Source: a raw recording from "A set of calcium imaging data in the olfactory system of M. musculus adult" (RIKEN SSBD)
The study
The authors use in vivo two-photon GCaMP imaging of sensory neurons, their axon terminals in glomeruli, and mitral/tufted cells, to compare activity during nasal airflow and during odors at several dilutions.

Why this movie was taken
It is one trial of a concentration series (valeraldehyde, benzaldehyde, blank) in a tracheotomized mouse under artificial sniffing, one cycle per 0.6 s (inferred). The odor, benzaldehyde 1:8100, is inferred from the file label. GCaMP3 (brighter when calcium rises) is in mitral/tufted cells, probably dendrites in glomeruli (inferred). Both panels show the same 509 x 24 µm strip, 0.66 µm per pixel, enlarged 3x. Top: fluorescence in gray, fixed contrast, lightly smoothed. Bottom: dF/F against the mean of 48-53 s, 4 µm blur: black no change, red +30%, yellow +80%, white +150% or more, blue -25%, cyan -50%. The 207 frames, 0.106 s apart, each average 3 scans and cover 48.0-69.8 s of a 73 s recording. Stimulus and sniff times are not recorded; odor onset near 55 s is inferred from other sampled trials in the series. There is no motion or bleaching correction, and detector offset is not subtracted. The recording may be uneventful.

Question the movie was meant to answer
Does fluorescence in the strip change during the trial, and if so where, when and in which direction, and does it follow the sniff cycle?

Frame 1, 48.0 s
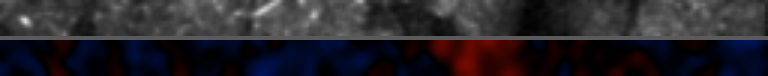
The strip probably crosses several glomeruli of the olfactory bulb, where mitral and tufted cells spread their apical dendritic tufts. In mice, all sensory axons entering a glomerulus come from neurons with the same odorant receptor, and they release glutamate onto these tufts. The tufts depolarize, calcium enters and GCaMP3 brightens, while periglomerular and granule interneurons inhibit the same cells. Airflow alone is reported to drive the sensory axons of about half of all glomeruli, more strongly for some receptor types than others (PMC13116878), so artificial sniffing could drive a glomerulus every 0.6 s. This trial asks what dilute benzaldehyde adds to that rhythm.

No odor is expected yet. GCaMP3 fills patches of fine-textured neuropil, with a few bright spots and a short, thin process that is probably a dendrite; the dark gaps between patches may be glomerular borders or blood vessels. One domain about 60 µm wide beside the darkest gap, within the size of a single mouse glomerulus, sits roughly 10% above its own pre-odor mean, while its neighbours are near or slightly below theirs. Its tufts are probably in an active moment, driven by airflow or spontaneous network bursting. One frame cannot tell whether the activity follows the sniff.

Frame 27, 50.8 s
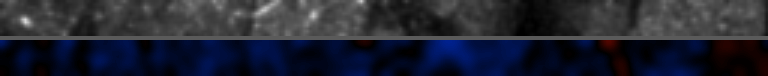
The tufts pulse together about every 0.6 s before the expected odor, matching the inferred artificial sniff. The domain around the thin process, about 75 µm across, swings most, by some 17% from trough to peak, with peaks near 48.2, 48.8, 49.4, 50.0 and 50.5 s. The 100 µm neuropil next to it and the domain beside the darkest gap swing by about 10% almost in step, while the domain beyond that gap and the end next to the 100 µm domain pulse only weakly and the far end shows no clear rhythm. At 50.8 s most tufts are simply in a trough, a few percent below their mean, so nothing is building up.

Airflow-driven glutamate release on each sniff, followed by calcium clearance, would explain the rhythm, and different mechanosensitivity of the receptor types would explain its uneven strength. The thin process pulses with its neuropil, as a dendrite of the same cells would. Pulsatile movement through focus could add to this, although sideways tissue shift stays near 0.1 µm.

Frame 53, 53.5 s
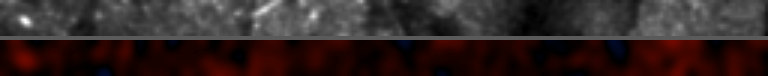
The tufts keep pulsing on every 0.6 s cycle without building up, so this still looks like airflow-driven, pre-odor activity. Most of the neuropil peaks together near 51.1-51.2, 51.7, 52.3, 53.0 and 53.5 s, at roughly 3-11% above its mean, and dips between. The thin-process domain remains the strongest, with the same swing of about 17% as before, so neither adaptation nor facilitation of the airflow response is evident.

The far-end domain keeps different time. It rises clearly at 51.2, 52.4 and 53.5 s, about every second cycle, and barely at 51.8 and 53.0 s. At 52.6 s it is still about 6% raised while the others have already dropped below their means. That difference suggests separate glomerular input, perhaps from sensory neurons that airflow only just brings to threshold, or slow spontaneous network activity.

The bright spots and thin process again brighten and dim with the neuropil around them, so pulsatile movement through focus may contribute a little. It would not easily give the far-end domain its own timing.

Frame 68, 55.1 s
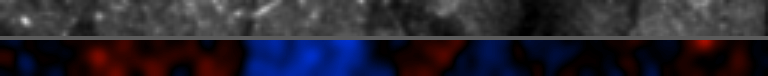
The first odor-related change is probably beginning in two neighbouring domains at once. Tufts around the thin process, in a domain about 75 µm across, have fallen from about 7% above their mean at 54.8 s to 14% below it at 55.1 s. Part of this is the normal trough of their sniff rhythm, but that trough usually stops at 8-10% below and should already be turning upward. In the same 0.1 s step the 100 µm domain next to them rises 13%, about twice its fastest earlier step, to 5% above its mean, so global dimming cannot explain the difference.

The timing fits the inferred odor onset. Benzaldehyde may have begun to excite some receptor types, while short-axon and periglomerular cells inhibit these tufts or their own airflow-driven input falls. The dip is small, so one moment cannot separate these from a weak sniff response.

Before this, the thin-process domain peaked at 53.5, 54.1 and 54.8 s, keeping the 0.6 s rhythm. The domain beside the darkest gap jumped to about 20% at 54.1 s, its largest pre-odor burst, and stayed mildly raised while others dipped.

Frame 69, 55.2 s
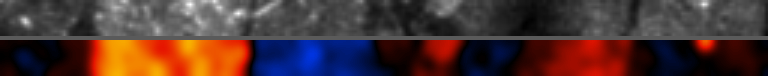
Benzaldehyde has now probably reached the sensory neurons, because tufts in one domain fire a strong, synchronized burst of calcium entry. The neuropil on the other side of the thin process, about 100 µm across and probably one large glomerulus, jumps from about 5% to 50% above its mean in one 0.1 s step, several times its pre-odor swings. Its fine texture stays in place and the rise stops at a sharp border, so tissue movement is unlikely. Shared glutamate input from one receptor type would recruit all these tufts together. A separate domain beyond the darkest gap, about 65 µm wide, rises to about 20%, suggesting weaker drive, and a bright spot in the far-end domain, perhaps a cell body or dendrite, rises about as much without its surrounding neuropil.

The adjacent thin-process tufts stay about 13% below their mean when their next sniff-driven rise should be under way, which weakens the focus-shift explanation. Their dip and the large domain's first rise began in the same step, so the large domain itself could have recruited lateral inhibition. A loss of sensory drive would look the same: in other mouse recordings, suppressed mitral and tufted calcium usually came with reduced glutamate input (PMC8059884).

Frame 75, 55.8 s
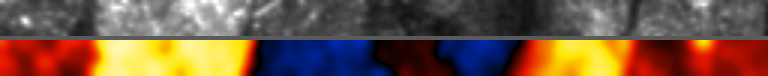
The tufts fire a second burst on top of the first, about 0.5 s later, the first sign that this odor response is paced by the artificial sniff. The large domain climbs to roughly 83% above its mean by 55.4 s, sags to about 72%, then passes 100% by 55.8 s. The domain beyond the gap follows the same timing, from 40% down to 29% and then to 80%. Calcium and GCaMP3 probably clear too slowly between inhalations, so successive bursts add up.

The domains at both ends of the strip stay near their means through the first burst, then reach about 20% with the second, and the far-end bright spot passes 50%. Odor may still be building up in the nose, so less sensitive receptors cross threshold one sniff later. However, a blank trial of nearly the same strip also shows weak rises of 10-20% at this time, so airflow switching or trace odor could contribute at the ends.

The thin-process tufts miss the airflow peak due near 55.4 s, sinking to 15-18% low, and recover only to 10% low with the second burst. The domain beside the darkest gap settles 6-8% low, after a bright patch on its border briefly rose. Inhibition or lost airflow drive fits this better than a focus shift.

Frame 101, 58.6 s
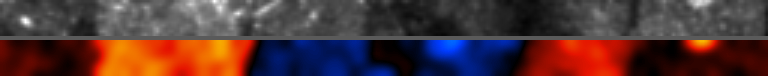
The odor response continues in clear pulses on every 0.6 s sniff, but it no longer builds. In the large domain calcium peaks at 55.8, 56.5, 57.1, 57.6 and 58.3 s, declining from just over 100% to 85% above its mean, and falls to roughly 45-60% between peaks. The domain beyond the gap pulses with it and fades faster, from 80% to 58%, and the opposite end declines from about 23% to 14%. Each inhalation probably delivers benzaldehyde and a burst of glutamate, with calcium clearing in between, while receptor adaptation or inhibition limits further build-up. The far-end bright spot instead stays around 50-60%, so it probably reports a cell or dendrite with its own timing.

Suppression takes two forms. The thin-process tufts keep their sniff rhythm, but its peaks now only reach their mean and its troughs about 12-15% below. The domain beside the darkest gap and the patch on its border sit about 8-13% low and lose nearly all their rhythm, swinging 2-3% where they swung 10% or more before odor. Their airflow response is therefore silenced. Lateral inhibition could do this, as could benzaldehyde reducing the sensory neurons' own activity.

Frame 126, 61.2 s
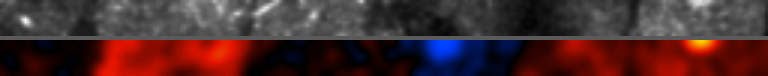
The odor response persists with every sniff, then breaks off at the end, probably because benzaldehyde is leaving the nose. In the large domain calcium peaks at 58.9, 59.4, 60.1 and 60.7 s, declining slowly from 82% to 72% above its mean, with troughs near 40%. After the 60.7 s peak it keeps falling through the point where the next rise should begin, to about 23% by 61.2 s, lower than any trough since onset. The domain beyond the gap behaves the same way, from peaks above 50% to 14%.

The thin-process tufts do the opposite: after a normal trough about 13% low at 61.0 s, they start their next rise and reach their mean by 61.2 s. Airflow therefore seems to continue while the odor-driven rise is missing, and excitation and suppression easing together fits odor removal better than growing inhibition. Recovery is uneven. The domain beside the darkest gap is back within about 5% of its mean, yet the patch on its border stays 15% low, while the far-end domain holds near 15-20% and its bright spot stays about 50% raised.

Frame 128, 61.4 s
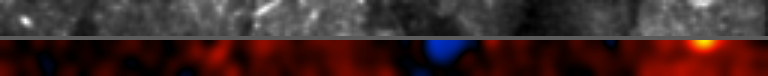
The tufts have lost nearly all their odor-driven calcium, which strengthens the view that benzaldehyde input has ended. The large domain falls from about 23% above its mean to 14% at 61.3 s and 6% by 61.4 s, and the domain beyond the gap from 14% to 4%. Both have now missed a whole sniff, because their last burst peaked at 60.7 s. Calcium clearance without a new burst explains this.

The airflow itself goes on: the previously suppressed thin-process tufts peak at about 14% above their mean at 61.3 s, 0.6 s after the last odor burst and their first clear rise above baseline since odor arrived. The domain beside the darkest gap also turns slightly positive, to about 6%. Inhibition may be lifting, or their own airflow input returning. Their opposite change from the adjacent large domain argues against uniform dimming or refocusing.

Low signal beside the darkest gap shrinks to a small patch on that domain's border, about 7-8% below its mean. The far-end domain stays near 20% and its bright spot remains strongly raised, suggesting slower calcium clearance or continued input.

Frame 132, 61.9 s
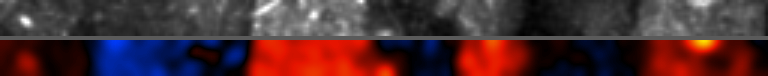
The glomeruli exchange states: tufts that were suppressed during the odor now fire, while the odor-excited large domain sinks below its baseline. Calcium around the thin process dips to about 3% below its mean at 61.7 s, then climbs to 12% and 30% above it by 61.9 s, past any pre-odor peak. The tufts beside the darkest gap do the same, rising from their mean to about 28%. This comes one sniff after the 61.3 s peak, so an ordinary airflow input probably triggers it and the tufts answer more strongly than before. Release from inhibition, rebound excitability or recovery of their own sensory input could explain that; a subset of mouse mitral and tufted cells is known to respond to drops in odor concentration (PMC6397952).

The large domain goes from its mean to about 9% below it, with no burst on this sniff, and the domain beyond the gap stays at its mean. Adapted receptors or inhibition left over from the odor burst could silence the large domain. The opposite changes meet at the same sharp border as before, so neither a uniform shift nor residual benzaldehyde in the same glomeruli fits. The far-end domain stays near 15-20% and its bright spot remains strongly raised.

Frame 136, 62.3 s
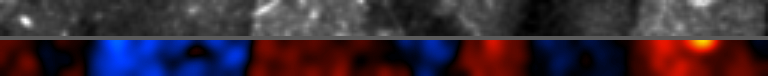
The tufts around the thin process and those beside the darkest gap complete their burst within one sniff. Calcium peaks at about 37% and 33% above the mean at 62.0 s and falls to 10% and 15% by 62.3 s. The peak follows the one at 61.3 s by about 0.6-0.7 s, so the returning airflow rhythm probably paces it. A fall over 0.3 s is not too fast for GCaMP3, whose fluorescence decays in about 0.2 s in beating heart cells (PMC4630588), so brief calcium entry is enough to explain it.

The large, odor-excited domain shows no pulse at all and slides from about 9% to 15% below its mean. Its tufts were firing with every inhalation less than two seconds earlier, so they probably now lack airflow input or are held down by inhibition recruited during the burst. The domain beyond the gap, also excited by odor, falls only to 3-4% below its mean, so strong excitation does not silence every glomerulus equally.

The far-end domain is at about 17-24%, and its bright spot stays raised by about 50%. Its sensory input probably lasts longer, or its calcium clears more slowly.

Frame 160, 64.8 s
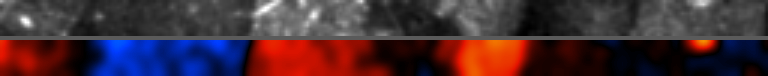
The tufts suppressed during the odor now burst strongly on every sniff. Around the thin process calcium peaks at 62.5, 63.1, 63.8 and 64.3 s, at about 42, 41, 35 and 30% above its mean, and falls to about 6-17% between peaks. The domain beside the darkest gap keeps step at about 36-45% and is rising again at 64.8 s. Both swing about twice as much as before the odor, or more, so the same airflow now evokes a larger response. Lifted inhibition, rebound excitability or enhanced sensory input could raise this gain, and the slow decline around the thin process suggests that the gain is fading there.

The large domain stays 13-17% low and has lost its sniff rhythm, swinging about 2% where it swung 11% before. Its tufts, or the sensory axons feeding them, are probably unresponsive after the strong odor drive. Movement through focus could not make its neighbour pulse by 25-30% while leaving it still. The domain beyond the gap pulses weakly around its mean, as before odor.

The far-end domain peaks near 28% at 62.6 s and returns to its mean by 64.8 s. Its bright spot fades more slowly, from about 59% to 33%, and the opposite end stays about 6-13% raised.

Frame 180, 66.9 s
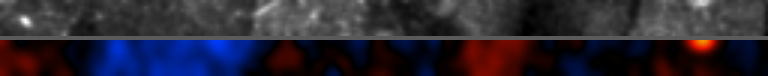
The two bursting domains begin to part ways. Tufts around the thin process still fire on each sniff, but their calcium peaks decline from 33% above the mean at 64.9 s to 29, 20 and 18% at 65.6, 66.2 and 66.7 s. Those beside the darkest gap hold 42-43% through 66.1 s and reach 32% at 66.6 s. Whatever raised the airflow response after odor therefore fades faster in one glomerulus than in the other. That would fit separate receptor types or inhibitory partners better than a shared cause. At 66.9 s both are in a trough, so the low values there do not mean that the drive has stopped.

The large domain is still 11-18% low, but small pulses of about 3-5% reappear in it from about 65.6 s, aligned with its neighbours. Its airflow response is probably starting to recover. The patch on the border beside the darkest gap, silenced during odor, again pulses to about 13% above its mean.

The far-end domain stays near its mean and takes little part, while its bright spot remains 25-40% raised, as if one cell or dendrite were active longer than the tufts around it.

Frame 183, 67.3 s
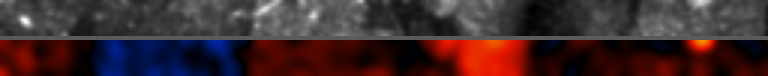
The next sniff drives another burst, strongest in the tufts beside the darkest gap. Their calcium goes from about 11% above the mean at 67.0 s to 22% at 67.2 s and 33% at 67.3 s, close to the height of the last burst at 66.6 s. Tufts around the thin process rise from 5% below their mean to 9% above it, within their pre-odor range, so ordinary airflow input could now account for them. The gap between these two domains keeps widening, which supports separate receptor types or different recovery after odor.

The large, odor-excited domain joins in visibly: it eases from about 15% to 7% low, a swing nearing its pre-odor size, although its whole level remains depressed. Its sniff response is therefore returning beneath a lasting reduction, which may be residual inhibition or lower ongoing sensory drive.

The domain beyond the gap pulses by only a few percent, as it did before odor. The far-end domain rises slightly, to about 7%, and its bright spot stays about 35% raised.

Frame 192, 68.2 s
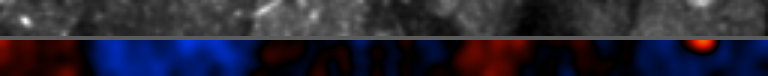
The tufts complete two bursts on consecutive sniffs, at 67.4 and 67.9 s. Beside the darkest gap calcium peaks at about 35% and 39% above its mean and falls to 10-12% after each. Around the thin process it peaks at 16-17% and returns to its mean, only slightly more than before the odor. Both keep the 0.6 s spacing, so airflow probably drives them, with an enhanced response persisting mainly beside the gap.

The large domain now pulses on the same sniffs, easing to about 5-6% low and sinking back to 11-13% low. Its rhythm has therefore largely recovered more than six seconds after its last odor burst, while its average level has not. That dissociation suggests that airflow input reaches these tufts again on top of a reduced baseline.

The thin process and bright spots brighten with the neuropil, so a small pulsatile movement may add to the shared component. It cannot easily explain the far-end domain, which joins the first burst at about 11%, skips the second and drifts to about 4% low.

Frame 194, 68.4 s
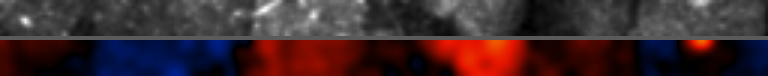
The tufts begin another burst on the next sniff, so airflow still paces them more than 13 s after the inferred odor onset. Beside the darkest gap calcium rises from about 10% above its mean at 68.2 s to 18% and then 31% by 68.4 s, about 0.5-0.6 s after the 67.9 s peak. Tufts around the thin process climb from their mean to about 15%, close to their pre-odor peaks, so airflow alone could nearly account for them.

The large, odor-excited domain eases from about 13% to 6% low on the same upstroke, and the domain beyond the gap goes from its mean to about 6% above it. Four domains with very different odor histories therefore share the timing of one input, while their size and resting level still differ. That fits a common sniff acting through receptor types and local circuits in different states.

The far-end domain recovers only from about 4% low to its mean. A shared pulsatile movement may contribute, but the rise remains much the strongest beside the gap.

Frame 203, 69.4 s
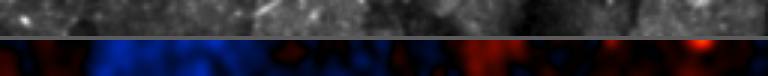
The tufts complete two more sniff-paced bursts. Beside the darkest gap calcium peaks at about 37% above its mean at 68.5 s and 31% at 69.2 s, with troughs near 10%. With the peaks at 67.4 and 67.9 s that makes four bursts about 0.6 s apart, continuing the rhythm present since before the odor. Around the thin process the same sniffs give about 21% and 18%, somewhat above the pre-odor peaks, so the enhanced airflow response has not fully ended there.

The large, odor-excited domain reaches about 2% low with each burst and falls to about 10% low between them, so its peaks have nearly regained its pre-odor mean. Its swing is close to its pre-odor size, which suggests that its airflow input has largely recovered, with a small remaining deficit in its resting level.

A shared pulsatile movement may add to these falls. However, the far-end domain is raised by about 5% at 68.7 s as the others drop, favouring separate glomerular timing.

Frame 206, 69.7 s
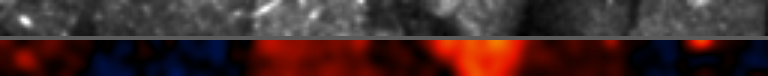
The tufts fire again about 0.6 s after the 69.2 s peak, so airflow still paces them some 14 s after the inferred odor onset. Beside the darkest gap calcium rises from about 14% above its mean at 69.5 s to 28% and then 36% by 69.7 s, with the patch on its border joining at about 16%. The smaller 69.2 s burst was therefore cycle-to-cycle variation, not the drive running down. This glomerulus, silenced during the odor, still responds more strongly than before it.

The thin-process domain climbs from just below its mean to about 15%, near its pre-odor peaks. The large, odor-excited domain eases from about 11% to 2% low, so its tufts respond to airflow with nearly normal size from a slightly lowered level.

The thin process brightens too, so a little pulsatile movement may contribute. The far-end domain, however, stays within about 1% of its mean, favouring separate glomerular input over a uniform shift.

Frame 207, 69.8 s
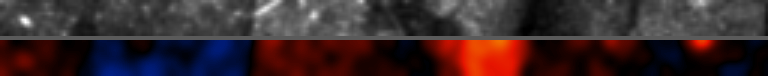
The last burst is passing its peak, and the tufts do not all turn at once. Beside the darkest gap calcium holds near 35% above its mean, while the thin-process domain slips from 15% to 9% and the large domain from about 2% to 6% low. These are single small steps, but they match the start of the falls after earlier bursts. Stronger or longer input probably sustains the domain beside the gap. The far-end domain stays near its mean and its bright spot remains about 23% raised.

The movie therefore ends before full recovery. Benzaldehyde probably drove the strong early response in the large domain and the one beyond the gap. After the odor the large domain fell below its baseline, lost its sniff rhythm and slowly regained it. The thin-process tufts and those beside the gap, suppressed during odor, burst beyond their pre-odor size instead, briefly in the first and to the end in the second. The pulses come every 0.6 s before, during and after odor, which strongly supports sniff pacing, although no airflow record confirms it.

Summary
Within each glomerulus, tufts of mitral and tufted cells share one receptor type's input, while interneurons inhibit them within and across glomeruli. Before odor the tufts pulse together about every 0.6 s, by up to 17% in the domain around the thin process. Near 55.1 s this domain dips as its 100 µm neighbour begins to rise. The neighbour passes +100% by 55.8 s, the domain beyond the darkest gap reaches about +80%, and both pulse with every sniff while slowly declining. Meanwhile the thin-process tufts keep a weakened rhythm below their mean, and those beside the gap go almost silent.

After the 60.7 s burst both excited domains miss the next sniff and collapse, probably at odor removal. The pattern then reverses. The large domain falls 15% below its mean and loses its rhythm until about 66 s, while the thin-process tufts and those beside the gap burst to about +40% on each sniff. The first fade toward their pre-odor size by about 67 s; the second stay enhanced to the end.

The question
Yes: fluorescence changes in both directions, with sharp domain borders, and it follows a 0.6 s cycle. The same period dominates most domains before, during and after odor, and also a blank trial of nearly the same strip, so the rhythm is probably airflow, not odor. The odor changes its size and level in each glomerulus.

Uniform dimming, bleaching or sideways movement cannot explain this: neighbours change oppositely, the large domain stays still while the one beside it pulses by 25-30%, and tissue shift stays around 0.2 µm or less. Movement in depth was not measured. The blank also shows weak rises of 10-20% from about 55.5 to 61 s in the large domain, the opposite end and a small patch, so part of the weak end responses need not be benzaldehyde. Without airflow or valve records, exact phase and cause remain open, and uncorrected detector offset makes the percentages approximate.

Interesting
1. Glomeruli exchange states after the odor. In a 1:300 trial the large domain fell into the same low, rhythm-free state within about 3 s, while odor still drove its neighbours, so strong excitation rather than odor removal may cause it. Receptor adaptation or inhibition could be responsible. The tufts beside the gap were also silenced and later burst in that trial. I am confident of the reversal, not of its cause. Imaging sensory terminals and tufts together, with GABA receptors blocked, would separate input from bulb circuitry.

2. Suppression and excitation begin in the same 0.1 s step, so their order is unresolved. Short-axon cells do link glomeruli and inhibit others (PMC6565375), but in other mouse recordings suppressed tufts nearly always showed reduced glutamate input (PMC8059884), so benzaldehyde may instead reduce these receptors' airflow response. Confidence in either is low. Faster imaging of glutamate and calcium over repeated trials, with recorded valve times and short-axon cells silenced, would test this.

3. A bright spot in the far-end domain rose with the first burst, before its neuropil, and was still about 23% raised at 69.8 s after that neuropil had returned to its mean. One cell or dendrite may fire longer or clear calcium slowly. Confidence is low, because movement in depth could mimic this. Volumetric imaging with a calcium-insensitive marker, plus targeted recording, would test it.

